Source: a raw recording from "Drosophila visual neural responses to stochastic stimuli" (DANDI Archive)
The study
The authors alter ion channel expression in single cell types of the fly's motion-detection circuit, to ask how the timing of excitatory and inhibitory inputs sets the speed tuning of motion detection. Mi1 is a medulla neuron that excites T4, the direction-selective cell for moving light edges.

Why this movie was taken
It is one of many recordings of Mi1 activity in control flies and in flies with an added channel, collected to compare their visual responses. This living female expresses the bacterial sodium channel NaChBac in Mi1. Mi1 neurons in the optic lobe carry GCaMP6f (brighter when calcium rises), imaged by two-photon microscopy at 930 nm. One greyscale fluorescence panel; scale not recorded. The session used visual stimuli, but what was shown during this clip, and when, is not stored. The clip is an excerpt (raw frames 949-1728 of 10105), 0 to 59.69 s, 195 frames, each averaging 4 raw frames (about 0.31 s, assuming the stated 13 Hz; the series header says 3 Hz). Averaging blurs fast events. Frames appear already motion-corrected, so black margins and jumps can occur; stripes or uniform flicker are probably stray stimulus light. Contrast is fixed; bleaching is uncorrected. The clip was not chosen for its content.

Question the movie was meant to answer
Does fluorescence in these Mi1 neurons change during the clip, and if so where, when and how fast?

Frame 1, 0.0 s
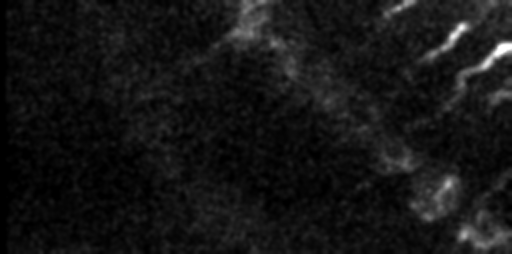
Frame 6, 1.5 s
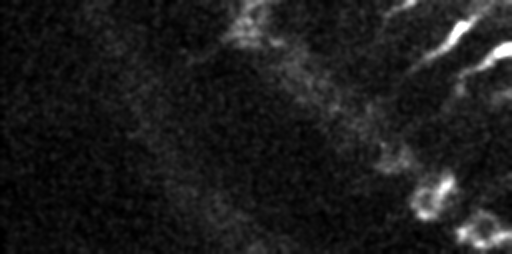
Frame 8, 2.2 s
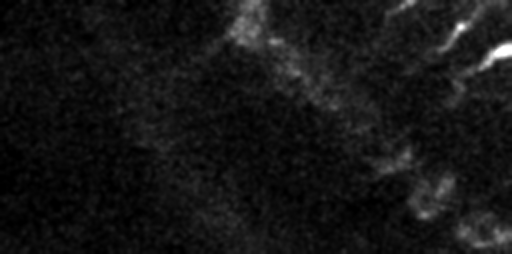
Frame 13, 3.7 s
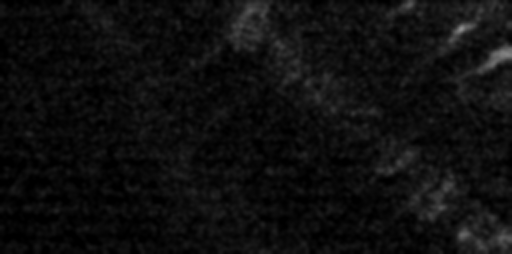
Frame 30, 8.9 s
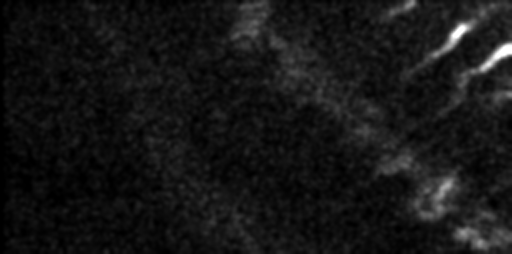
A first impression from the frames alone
One Mi1 column fires a large calcium transient during a population low phase, with a smaller repeat about 1.2 s later. The ring and bar more than triple between about 4.0 and 4.3 s with an unchanged outline, are back near their low level by 4.9 s, and rise again at about 5.5 s. The other arbors gain much less and the neurites gain only part as much. Background light is steady, so uniform stray light does not explain it. Control Mi1 cells are thought to give mainly graded, stimulus-locked responses. Inference: added NaChBac may let one column regenerate a depolarisation without the shared drive. Local visual or network input and a brief local focus change remain possible.

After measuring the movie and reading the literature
One Mi1 column flashes while its neighbours stay dim
In a fly whose Mi1 visual neurons carry an added bacterial sodium channel, one column lit up about threefold for under a second while neighbouring columns stayed near their low level; whether the channel or something the fly saw caused it is untested.

The cause of this flash cannot be tested here: there is no stimulus log, no raw 13 Hz trace, no recording in darkness and only one control fly. The all-or-none firing that a regenerative channel might give was tested and not found in this column.

What is seen is solid. In one column of one fly, the ring and its bar rose about threefold in a single 0.31 s frame and were nearly back 0.6 s later. The four other measured arbor regions were within 6-14% of their low level at that frame, and neurites and the far layer within 28%. The ring kept its pattern, the image barely moved and the pixels were not saturated. A blind map shows one compact source. The isolation is brief: one frame later the cluster and middle band were at 1.5x, and the weaker repeat at 5.5 s came with neurites at 1.7-1.8x. The column reaches similar levels at other times.

Averaging four raw frames cannot make a one-column flash, but it can merge several quick events, blunt peaks and hide rise order. A single optical plane hides any axial shift smaller than the arbor. A one-minute excerpt cannot give a rate for a fly, and display clipping can make peaks look equal. Motion correction is unlikely to be the cause, since shifts were small.

Other movies permit a narrow comparison. Solitary low-phase events were found in 4 of 4 NaChBac movies from 3 flies (2 in 7 ROIs, 16 in 12, 9 in 12, 53 in 14), 0 in 11 control ROIs and 1 in 13 slowpoke ROIs. They are convincing by eye in the main movie and in fly 3214; 853 is mixed and 870 has stray-light bands. A second, simpler residual scan gave control 5 and same-fly movie 870 none, so the split depends on the detector.

Fly 3214 shows sharp column-by-column transients. After clipped pixels were removed and small peaks included, its peak variation was 0.29, against 0.46-0.54 in the other movies, control included; bimodality did not differ by genotype. Its events gather in the active phases. Thus more uniform peaks are seen in 1 of 3 NaChBac flies and may reflect the channel, its expression level or the stimulus.

The nearest work opened reports NaChBac in Kenyon cells, where it lowered excitability, and cites plateau depolarisations elsewhere. Mi1 normally follows local luminance, so an ordinary local response is the safest account. The source paper itself was unreadable. What is left as new is a description: a column that lit up alone.

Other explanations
1. NaChBac makes one column amplify or regenerate a small drive (about 35%). For: solitary events in 4 of 4 NaChBac movies (3 flies) against 0 of 1 control and 1 weak event in slo; fly 3214 has sharp single-column transients over a quiet floor; NaChBac is described as giving depolarisations over 100 ms. Against: uniform amplitudes in only 1 of 3 NaChBac flies. With clipped pixels removed and small peaks counted, peak CV is 0.29 in 3214 but 0.51 (main), 0.47 (870), 0.46 (853), 0.54 (control), 0.49 (slo); the bimodality coefficient does not separate genotypes (3214 0.55, main 0.54, control 0.51, slo 0.49, 853 0.47, 870 0.42). With a high peak threshold, control (0.22) was more uniform than the main movie (0.40). 3214 events gather in high phases, so they are linked to the shared drive.
2. Focus or brain motion (about 4%). Against: small shifts, unchanged neighbours, same pattern.
3. Stray light, scan or splice (under 1%). Against: compact source, steady background.
4. For the between-movie difference only: unequal brightness, expression or stimulus. Control has a smaller modulation (median peak dF/F 0.97 against 2.6 and 5.7). Normalising kept control at zero, but one control cannot exclude this.
Remaining few per cent: other causes, such as behavioural state.

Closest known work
Nearest opened: PMC12487611 (passages). Same: NaChBac in Drosophila neurons; its introduction cites plateau-like depolarisations and raised spontaneous activity. Differs: Kenyon cells, where NaChBac reduced spiking and odour-evoked calcium; no Mi1. Left as new: one description of solitary column transients in NaChBac Mi1, cause unknown.
PMC8891015 (passages): Mi1 voltage under white noise. Same: Mi1 follows local luminance. Differs: voltage, no NaChBac.
PMC13643278 (passages): channel localisation in T4/T5; different cells, no NaChBac in the passages read.
PMC9474608 (source): tried, not available.

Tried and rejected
Rejected as the cause of frame 15: stray light, registration jump, focus, saturation. Fixed phase in the 10 s cycle: not found. Local residual activity does repeat weakly from cycle to cycle, just above shuffled data in every movie (r 0.08-0.14 against 0.05-0.10), so some local stimulus locking is possible.
All-or-none test: came out against for the main movie; supported only in part in 3214. My earlier CVs (0.07-0.20 in chosen 3214 columns, median 0.16) dropped small peaks and included clipped pixels, so they overstate uniformity.
Detectors that do not separate genotypes: tile residuals gave main 19, 870 0, 853 3, 3214 71, control 5, slo 9. Counters at fixed fold change were set aside because dim, noisy ROIs inflate them: 2.21, 9.33, 6.04, 18.31, 0.10 and 1.55 per ROI-minute, in the same order, and 0.56, 2.88, 2.29, 6.33, 0.06 and 0 per ROI.
Stimulus readout from stray light gave phases only.

